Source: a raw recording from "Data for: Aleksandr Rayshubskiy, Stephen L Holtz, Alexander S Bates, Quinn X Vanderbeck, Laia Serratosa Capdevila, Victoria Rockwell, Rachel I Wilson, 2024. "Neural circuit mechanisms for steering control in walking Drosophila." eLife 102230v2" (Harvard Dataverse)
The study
The paper concerns neural control of steering in walking Drosophila. This deposit holds 177 volumetric two-photon trials of the central complex from four experimental and four control flies, collected to test the effect of pump puffs meant to activate P-EN1 neurons; controls apparently lack the P-EN1 driver.

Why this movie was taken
It is one experimental trial of many, not chosen for its content. Labels suggest GCaMP6f in E-PG compass neurons and the ATP-gated channel P2X2 in P-EN1 neurons (inferred). The fly is living, presumably tethered on a ball; walking is not shown. Top: green, channel 1 (inferred GCaMP6f); magenta, red detector, source unknown. Bottom: green dF/F of the same field, black-red-yellow-white for 0 to 1.1, relative to each pixel's 20th percentile. Inferred puffs at 20.3, 30.2, 49.9 and 59.5 s; substance (presumably ATP), dose and site unrecorded. 250 frames, 0.2421 s each, 0 to 60.5 s. Each frame averages 3 volumes of 16 planes (nominal 5 µm step), so depths overlap. Smoothed, no motion correction: brain movement can alter dF/F. Neuropil unnamed (possibly ellipsoid body, oblique); orientation and scale unknown.

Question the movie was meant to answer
Where and when does the green signal change during the trial, and does any change relate to the puff times?

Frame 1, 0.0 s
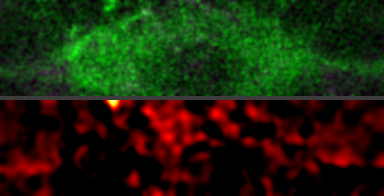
The E-PG compass neurons probably supply most of the calcium signal here. Their arbors appear to fill an arched, ring-like neuropil, perhaps the ellipsoid body seen obliquely, around a dimmer core where the ring would have its hole. In other work, each E-PG neuron occupies one wedge of this ring and projects to the protocerebral bridge. Recurrent excitation and broad inhibition confine activity to one "bump" that tracks heading. P-EN1 neurons carry turning signals from the bridge back to the ring, offset by about one wedge, and so push the bump around as the fly turns. The experiment appears to exploit that loop: if P-EN1 cells carry P2X2, puffed ATP should depolarise them and shift or reshape E-PG activity. The first inferred puff is about 20 s away.

For now the compass is in its unstimulated state, with no clear single bump. GCaMP is brighter along one flank of the arch, but dF/F there is low, so that brightness probably reflects dense arbors or expression rather than current firing. Modest, patchy elevation spans the crown between the flanks; it could be a weak, broad bump or noise. The strongest spot lies outside the main arch, at the field's edge, where brain movement could produce it.

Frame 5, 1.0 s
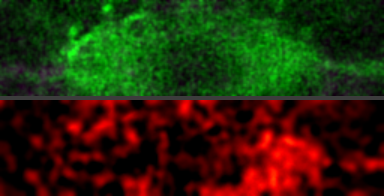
E-PG activity is probably gathering into a broad bump on the flank opposite the one with the brightest resting GCaMP. dF/F there is already raised at 0.2 s, stays patchy through 0.7 s, and by 1.0 s fills much of that flank as one continuous patch, while the rest of the arch remains speckled. The raw GCaMP signal brightens there too. Recurrent excitation among neighbouring wedges, with inhibition of the others, would produce such a patch. Because it precedes the first puff by about 19 s, it is spontaneous; a turn or a strengthening of the heading signal could drive it, but walking is not shown.

Some brain movement is likely: the spot outside the arch shifts inward and loses its high dF/F. That could exaggerate the flank's outer border, but less easily explains a rise across its interior. The crown's elevation breaks up within a frame, so it was more likely noise or movement than a weak bump.

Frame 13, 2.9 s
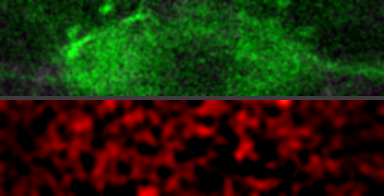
The E-PG neurons do not hold the broad patch of activity they had built on one flank. At 1.2 s that flank is still raised, though less evenly and spread toward the crown. By 1.9-2.2 s only scattered patches remain, and after a partial return at 2.7 s, much of its interior is near baseline at 2.9 s. The raw GCaMP signal there dims too, while the opposite flank stays bright with only weak, speckled dF/F. No equally strong patch appears elsewhere, so a bump travelling around the ring is not supported.

A fall over about a second fits neurons that stop firing while GCaMP6f releases its calcium. The drop from 2.7 to 2.9 s is quick for that decay alone, so noise or brain movement probably contributes. The earlier "bump" is better called a brief, spontaneous rise. Perhaps recurrent excitation was too weak to sustain it, or activity became too diffuse to detect. The first puff is still over 17 s away.

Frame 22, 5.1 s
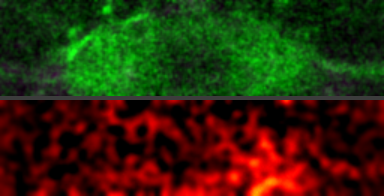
E-PG neurons of the same flank become active again, so this part of the compass is repeatedly recruited rather than silenced. dF/F across much of the flank rises by 3.4 s and stays raised, though patchier, to 4.1 s. It drops to the speckled background in a single frame at 4.4 s, is back in the next, and by 5.1 s spreads through much of the flank's interior, reaching its highest level of this interval. The raw GCaMP signal is brighter there too, while the opposite flank shows no comparable rise. A dip that lasts one frame is briefer than GCaMP6f decay and recovery should allow, so it is more likely noise or a depth shift than a pause in firing.

A rise that holds one place fits a weak bump that waxes and wanes at a roughly steady heading, so my earlier suggestion that recurrent excitation failed was premature. Part of the active arbor may also lie beyond the imaged edge, with brain movement bringing it in and out. Movement alone fits less well: the edge spot outside the arch flares at 3.6 and 4.4 s, out of step with the flank. With the first puff about 15 s away, this is still spontaneous variation.

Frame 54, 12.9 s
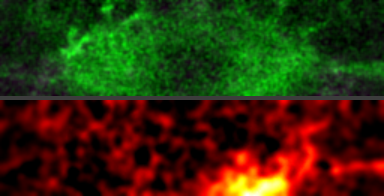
The E-PG neurons of the same flank slowly build their strongest activity so far. dF/F flickers from frame to frame between about 6 and 8 s but keeps a steady average, near that of 5.1 s, then climbs: the lower half of the flank averages about 0.3 at 6-8 s and 0.5 at 10-12 s. The patch first reaches the top of its scale at 10.9-11.2 s, filling the flank from the lower border to its middle, and raw GCaMP brightens there. By 12.9 s activity is nearly as strong but concentrated at the lower border, while the upper flank sinks to background and the opposite flank stays low. This strengthens the case for a real bump: a few wedges reinforce one another while inhibition quiets the rest. The downward concentration could mean the bump is turning toward wedges beyond the field, or simply sharpening.

Brain movement may add to the picture at 12.9 s, when the bright fibre over the opposite flank changes shape slightly. It could explain the thin rise along the active flank's outer border and some of that in the lateral process, though calcium in E-PG axons is possible there. A climb over several seconds is hard to explain by such small movement. The first puff is still about 7 s away, so E-PG activity can build strongly without it.

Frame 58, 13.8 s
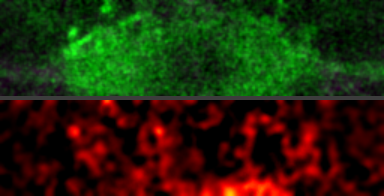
The E-PG activity on the lower flank fades over about a second, retreating into a strip at the lower border. The bump's upper part goes first: by 13.4 s dF/F in the flank's interior is near background, while the border stays strong through 13.6 s, then drops clearly by 13.8 s. Raw GCaMP dims there too. The opposite flank and crown gain only speckles, so the activity has not jumped elsewhere in view.

The gradual phase fits reduced firing as calcium clears, or a bump turning into wedges below the field; the surviving strip favours neither. The final drop is fast for GCaMP6f decay alone and coincides with another change in the fibre over the opposite flank, so brain movement probably contributes. The lateral process fades roughly in parallel, which fits calcium in E-PG axons or shared movement. The first puff is still over 6 s away, so large falls, like large rises, occur without it.

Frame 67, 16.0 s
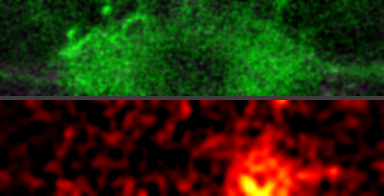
The E-PG neurons of the same flank go quiet and then recover over about a second and a half. The strip left at the lower border is weaker by 14.1 s and lost in the background by 14.6 s, when the flank's raw GCaMP is also dim. Activity flickers back at that border at 15.1 s, is patchy through the lower flank at 15.6 s, and climbs in steps until by 16.0 s it fills the lower half, strongest at the border, with raw GCaMP brightening too. It is then close to, but a little below, its level at 12.9 s. The opposite flank stays low, as expected if inhibition confines activity to neighbouring wedges.

Reappearance at the border before spreading upward fits a bump returning from wedges below the field, or the same wedges re-igniting; a hidden bump could also explain the silence at 14.6 s. The climb is slow enough for GCaMP6f to follow. The fibre over the opposite flank bends by 16.0 s, so brain movement may add a little. The first puff is still about 4 s away, so these wedges can fall silent and recover without one.

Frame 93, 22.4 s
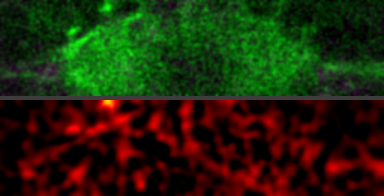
The E-PG neurons of the same flank fire their strongest burst so far within half a second of the first inferred puff, then decline over the next second or two. Before the puff the flank is already active: dF/F climbs at the lower border through 17.0 and 18.2 s, touches the top of its scale at 19.2 s, and is weaker and spread up the flank at 20.2 s. With the puff at 20.3 s, the lower flank brightens at 20.4 s and saturates broadly at 20.7-20.9 s. Its average, about 1.0, is roughly double the level just before, and no earlier rise passes 0.65. Raw GCaMP brightens too, the opposite flank stays low, and the brain shifts by less than a pixel, so sideways movement is an unlikely cause.

The delay and place suit ATP-gated current in P-EN1 cells exciting E-PG neurons here; in dissected brains, activating P-EN neurons reliably raises E-PG calcium (PMC5440168). One puff landing on an already active flank cannot settle causation. The flank is back near its pre-puff level by 21.1 s and stays there to 21.9 s. At 22.4 s it drops to near background in one frame, faster than GCaMP6f should clear, so a depth shift probably exaggerates that dip. The lateral process rises with the burst and outlasts it, which fits E-PG axons or shared movement.

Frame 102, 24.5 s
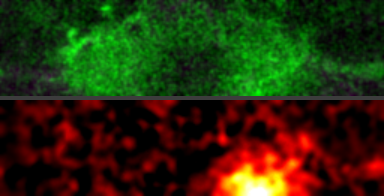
The E-PG neurons of the same lower flank stay moderately active for about a second and a half more, so the drop at 22.4 s was a flicker and not a loss of the bump. Activity is back at the border in the very next frame, at 22.6 s, and holds there through 23.1 s, then is a little weaker and spread more diffusely up the flank by 23.8 s. At 24.1 s the flank is dark for one frame, at 24.3 s the border is active again, and at 24.5 s dF/F fills the lower flank and touches the top of its scale at the border, where raw GCaMP also brightens. The opposite flank stays low.

The slow trend, a gradual decline from the post-puff level, fits a bump that weakens or drifts below the field. The swings at 24.1-24.5 s are harder to read as firing: the lateral process dips and rises with the flank, and GCaMP6f should not fall and recover within single frames. The opposite flank's fibre changes little, so sideways movement is a weak explanation, but a depth shift could produce them. The 24.5 s peak comes about 4 s after the puff and averages only about two thirds of the puff-time burst, so there is no reason to call it puff-driven.

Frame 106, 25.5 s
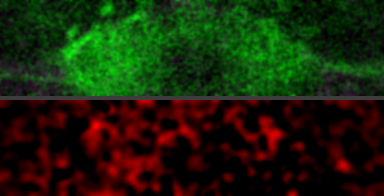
The E-PG neurons of the lower flank cannot sustain the burst. Within one frame (24.8 s) dF/F at the border falls to roughly half or less, by 25.0 s only weak patches remain, and by 25.5 s the lower flank is near background, with its raw GCaMP dimmer too. Silenced cells clearing calcium would explain the later decline, but a peak that appears and collapses in single frames is sharper than GCaMP6f usually allows after strong firing. A brief depth shift therefore probably inflated the 24.5 s maximum more than I allowed.

At 25.3 s moderate activity occupies the middle of the flank instead of the border, and at 25.5 s only a faint patch remains higher up. The bump may be drifting toward the crown while weakening, but two frames are thin evidence. The slight, broken rise in the opposite flank at 25.5 s coincides with its fibre straightening, so movement is likelier than a relocated bump. This loss, about 5 s after the puff, resembles earlier spontaneous ones.

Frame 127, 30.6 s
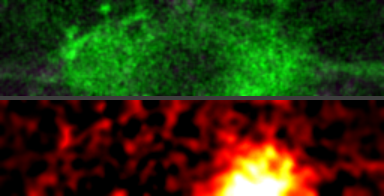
The E-PG neurons of the same lower flank fall to their quietest state, then fire a saturating burst right after the second inferred puff. The flank's interior drops below its own baseline at 25.8-26.4 s, revives briefly at the border near 27 s, and is deeply silent from 28.3 to 30.1 s. With the puff at 30.2 s, the flank returns to baseline at 30.4 s and by 30.6 s dF/F saturates across its lower half, with raw GCaMP brightening broadly. The brain barely shifts between these frames, so movement is an unlikely cause.

The timing suits ATP-driven P-EN1 cells exciting these wedges or pulling in a bump from elsewhere. A burst followed the first puff at the same delay and in the same place, when the flank was already active; now it starts from silence. P-EN1 drive therefore seems able to create activity here as well as strengthen it. Unprompted rises at 16 and 24.5 s were smaller, so coincidence is becoming a weaker explanation, though two puffs are few. During the silences no part of the field brightens in compensation, so a bump hidden below the field remains possible but unsupported, and my suggested drift toward the crown gains no support.

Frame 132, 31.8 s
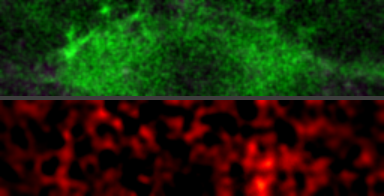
The E-PG neurons of the lower flank carry the burst to its peak at 30.9 s, about 0.7 s after the inferred puff, then fall almost silent within a second. The dF/F patch is widest at 30.9 s, the broadest of the trial so far, shrinks toward the lower border at 31.1 s, drops below saturation by 31.3 s and leaves only weak remnants at 31.8 s, while raw GCaMP dims. This graded decline over several frames fits firing that stops while GCaMP6f clears its calcium, for which fly imaging has assumed a decay constant near 0.6 s (PMC5440168). The patch does not slide along the arch and the opposite flank stays low, so no bump moving in view is supported; one could still have left below the field.

The lateral process rises and fades with the burst, which again favours E-PG axons, though shared movement remains possible.

The two puffs gave bursts of the same place and timing with different endings: after the first, the flank settled back to moderate activity, whereas now it returns to near silence. Each ending resembles the state before the puff, so P-EN1 drive may add a transient to whatever the compass was doing. The peak is about twice the strongest unprompted rise, which argues against coincidence.

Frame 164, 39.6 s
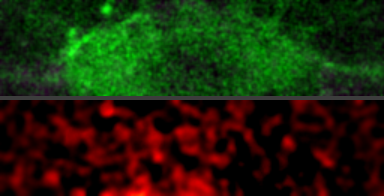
The E-PG neurons of the previously active flank stay mostly quiet for the rest of this interval, about 2-9 s after the second puff. The last remnants fade by 33.0 s. By 34.5-36.9 s the flank's lower interior sits at or below its own baseline and raw GCaMP there is dim, the longest lull so far. A moderate patch returns in mid-flank at 38.2-38.7 s, with slightly brighter raw GCaMP, but is gone by 39.2 s. These wedges can therefore still be recruited, but not strongly or for long.

During the flank's silence at 36.9 s, and more clearly at 39.6 s, dF/F rises along the lower edge, beneath the core and the inner part of the opposite flank. This could be the bump entering wedges mostly below the field, but each rise is brief, the dim core makes dF/F noisy, and across the lull as a whole that region is no brighter than usual. The burst has already ended, and the flank was just as silent in the two seconds before the puff, so the lull looks like a return to that state more than a lasting P-EN1 effect.

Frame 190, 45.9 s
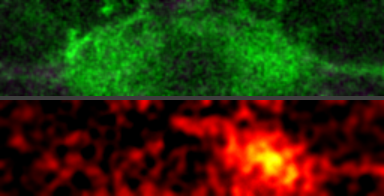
The E-PG neurons of the long-quiet flank recover in flickers and then fire a brief, strong burst, nearly 16 s after the second inferred puff and 4 s before the third. Their interior stays near baseline through 41.8 s. A moderate patch with an arm toward the crown appears in mid-flank at 43.0-43.3 s and is gone by 43.7 s. Weak patches return at 44.9 and 45.4 s, sink to speckle at 45.7 s, and at 45.9 s a broad, strong focus fills mid-flank, with raw GCaMP clearly brighter and the opposite flank low. So the wedges do not ramp smoothly: they light up repeatedly, as if recurrent excitation starts a bump that does not hold. Sideways movement would not easily raise the whole interior, though a jump within one frame leaves room for a depth shift.

This activity peaks in mid-flank, weakens toward the lower border and has an arm reaching the crown, as the 43.3 s patch did. Earlier bursts mostly peaked at the border, so the bump has probably formed a wedge or so higher, perhaps at a different heading. The rise beneath the core at 39.6 s faded within about two seconds, so my hint of a bump hidden there loses support. The lateral process rises with this burst too, favouring E-PG axons.

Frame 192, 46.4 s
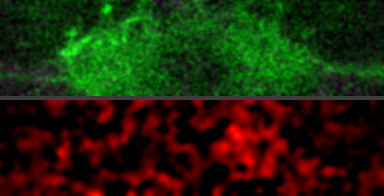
The E-PG neurons lose the mid-flank burst within about half a second, so the bump I described as forming at a new position did not last there. By 46.2 s dF/F in the focus is clearly lower and the arm toward the crown has broken up. By 46.4 s only weak patches remain, mainly on the flank's inner and upper side, and raw GCaMP there is dimmer.

A stepwise fall like this fits firing that stops abruptly while GCaMP6f clears its calcium. The fibre over the opposite flank barely changes during the first step, so sideways movement is an unlikely cause; it bends during the second, so movement may exaggerate that one. The lateral process fades alongside, again fitting E-PG axons.

No comparable patch appears elsewhere, and the inner remnants are too weak to show a shift toward the crown. My suggestion of a different heading rests on this burst and the weaker patch of 43.3 s, both shorter than a second. The third inferred puff is still 3.5 s away, so this rapid loss is spontaneous. The burst was also smaller than those after the first two puffs, never reaching the top of the dF/F scale, and it lay higher in the flank.

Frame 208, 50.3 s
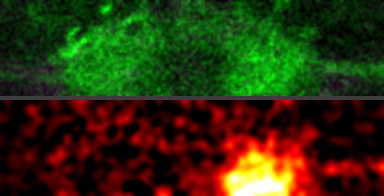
The E-PG neurons of the lower flank fire a strong burst at 50.3 s, about 0.4 s after the third inferred puff, much as they did after the first two. Between bursts they only flicker: the mid-flank remnants fade, the lower flank flares for one frame at 47.4 s, and speckle returns by 47.6-48.4 s. A modest patch re-forms in mid-flank by 49.1 s and is still there at 49.6 s, but at 50.1 s the lower flank averages only about 0.2. By 50.3 s it averages about 0.8 and dF/F saturates at the lower border, with raw GCaMP brightening broadly, while the opposite flank stays low.

The same delay, place and strength after three puffs make P-EN1 drive the likely cause: ATP-gated current in P-EN1 cells could excite these wedges or pull the bump to them. The mild patch beforehand was weak and higher up, so it may have been a bump that P-EN1 input then strengthened and moved, but it need not have contributed: the second burst began from silence. Unprompted rises have reached only about half to two thirds of these peaks.

The opposite flank's fibre bends and breaks up, so puff-related brain movement may add to the jump, though the shift is about a pixel and would not easily brighten the whole lower flank. The lateral process rises too, which fits E-PG axons or shared movement.

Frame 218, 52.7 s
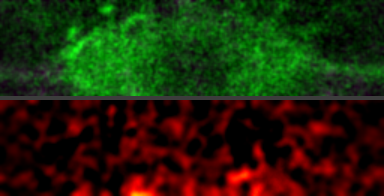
The E-PG neurons of the lower flank hold their burst at a peak through 50.5-50.8 s, about 0.6-0.9 s after the third inferred puff, then stop firing abruptly. Activity shrinks to a strip at the lower border by 51.0 s and is nearly gone by 51.5 s, with raw GCaMP dimmer. This rise and fall closely matches the second puff's, so a brief P-EN1 drive gains support; no unprompted rise has come close to this size.

The silence does not hold: the same wedges partly recover at 52.0 s, to about half the burst's strength, probably through recurrent excitation, then fade again by 52.7 s, when the upper flank falls below its baseline. The lateral process largely follows the burst and the recovery, again fitting E-PG axons or shared movement.

At 52.7 s a small, fairly strong focus appears at the lower border, near the inner part of the opposite flank. As at 39.6 s, the bump may have moved into wedges mostly below the field, but one frame beside the noisy core cannot establish that.

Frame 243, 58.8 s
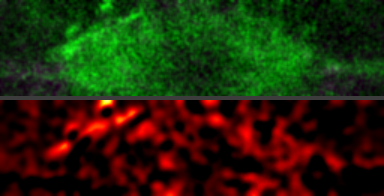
The E-PG neurons of the lower flank flicker several times after the third puff's burst, always weakly, and are only patchily active 0.7 s before the fourth inferred puff. At 53.7 s dF/F fills the lower half of the flank with brighter raw GCaMP, but it is nearly gone by 54.4-54.7 s. Smaller flares follow at 54.9 and 55.9 s, at the border at 57.1 s, and through the flank at 58.1 s, with a brief dark spell at 57.6 s. None exceeds about a third of the puff-time peak. Recurrent excitation probably keeps re-igniting these wedges without holding a stable bump.

The focus near the opposite flank's inner part is only a faint patch at 54.7 s, when the active flank is quiet. A bump shifting into wedges below the field would predict clearer alternation, so that idea gains little. The lateral process stays low during the 53.7 s revival, so my case for E-PG axons there weakens.

At 58.8 s the rise follows the opposite flank's straightened fibre and the edge spot, with dark bands beside it. The whole brain is shifting here by more than at any earlier moment of the trial, so movement is likelier than a new bump, and dF/F from now on needs extra caution.

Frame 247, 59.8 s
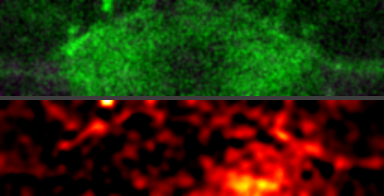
The E-PG neurons of the lower flank begin another rise at 59.8 s, about 0.3 s after the fourth inferred puff. The flank is only speckled at 59.0 s. At 59.3 s a moderate focus stands at the lower border, and it weakens again at 59.5 s. By 59.8 s it has broadened through the lower flank and grown stronger, with slightly brighter raw GCaMP, while the opposite flank stays low. The rise is still modest, well below the bursts that followed the first three puffs.

A start this soon after the puff fits the earlier pattern and P-EN1 drive. The focus at 59.3 s came before the puff, but it was no larger than the flickers of the preceding seconds, so it says little about what triggers the later rise.

Brain movement complicates this interval. The brain moved to a new position about a second before the puff and remains displaced, which explains the bright thin rises along the opposite flank's fibre and the active flank's outer border. The displacement is nearly steady from 59.3 to 59.8 s, so it would not easily produce the broad interior rise that follows the puff. The lateral process does not rise with the flank at 59.8 s, so it cannot separate axonal calcium from movement.

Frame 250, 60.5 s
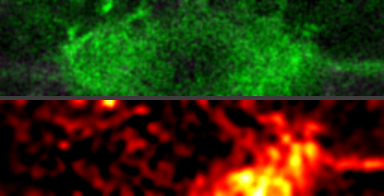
The E-PG neurons of the lower flank fire a saturating burst at 60.0-60.3 s, about half a second or more after the fourth inferred puff. In one frame the lower flank's average dF/F triples from its level at 59.8 s to more than 1.1, and raw GCaMP brightens broadly. At 60.3 s the burst is only slightly weaker. By 60.5 s it has fallen by about half, but the flank is still strongly active, with a bright patch at the lower border and an arm up the outer side. Size, place and delay resemble the bursts after the first three puffs, and no unprompted rise in the trial came close. Brief P-EN1 drive onto these wedges is now the better reading, though four inferred puff times prevent proof.

The opposite flank stays low, fitting inhibition that confines activity. The outer arm could be a bump spreading unevenly, or partly the brain's displaced position. That displacement hardly changes as the burst rises, so sideways movement does not explain it, but depth movement could add to it. The lateral process rises with the burst, peaks a frame later and is fading at 60.5 s, which again fits E-PG axons or shared movement. The trial ends before any silence can be seen.

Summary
In other work, E-PG neurons tile the ellipsoid body in wedges. Their calcium forms a single heading bump about 100° wide, which P-EN neurons shift as the fly turns (PMC5440168). Here the GCaMP signal, probably from E-PG arbors, repeatedly rose in one flank of an arch while the opposite flank stayed low. That suggests a local bump that waxed and waned, part of it perhaps below the field.

Before any puff, activity in the flank built slowly, reaching an average dF/F near 0.6 at 10.9-12.4 s. It faded by 14.6 s and rebuilt to a similar level at 18.2-19.2 s. Saturating bursts then followed every inferred puff: 20.7-20.9 s after the first (20.3 s), 30.6-31.1 s after the second, 50.3-50.8 s after the third and 60.0-60.3 s after the fourth. These four averaged about 1.0-1.3 at their peaks and were the largest of the trial. The first subsided to moderate activity, the second to near silence, and the third to near silence with a partial recovery at 52.0 s; the trial ends during the fourth. A mostly quiet spell filled 33-43 s, and a smaller, unprompted burst higher in the flank came at 45.9 s.

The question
Where: the main changes lie in one flank, mostly its lower half and probably continuing below the field (13.8, 30.6, 60.5 s), with little in the opposite flank. When: slow spontaneous rises and falls, plus four sharp bursts locked to the puffs.

The puff relation is strong in this trial. The flank began to rise within one or two frames of each puff, peaked within about 0.3-0.9 s, and did so from moderate activity (first puff), deep silence (second) or weak flickering (third and fourth). No unprompted rise passed about 0.65. Sideways brain movement was too small, or too steady, to explain the jumps. In one trial each from two other experimental flies, signal rose at one place after every testable puff. One control trial showed no consistent rise. The other rose after some puffs, including one large rise, but not reliably. This fits P-EN1 drive. It does not prove it: puff times and substance are inferred, two control trials are few, and depth movement was not measured.

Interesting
First, the puff response was of similar size whether these wedges were already active (20.3 s) or silent (30.2 s). P-EN1 input may therefore create activity here, or pull a bump to these wedges, and not only amplify what is present. Confidence is moderate with four puffs. Puffs triggered at measured bump positions and strengths, in experimental and control flies, would test this.

Second, the spontaneous activity also kept returning to the same flank, with no bump clearly travelling through the arch. The heading may have been steady while bump strength varied, perhaps with walking or arousal; bump amplitude does vary with turning speed (PMC5440168). I am fairly sure of the recurrence, unsure of the cause. Imaging the whole ring with ball tracking would test it. Some one-frame dips and peaks (22.4, 24.1, 24.5 s) are probably not firing.

Third, the lateral process brightened with all four puff bursts and followed the flank's slow rises too, but stayed low during the 53.7 s revival and lagged at 22.4 s. It may carry E-PG axonal calcium, other labelled axons, or movement. Confidence is low. Motion-corrected, plane-resolved imaging with a calcium-insensitive marker, plus single-cell labelling, could separate these.

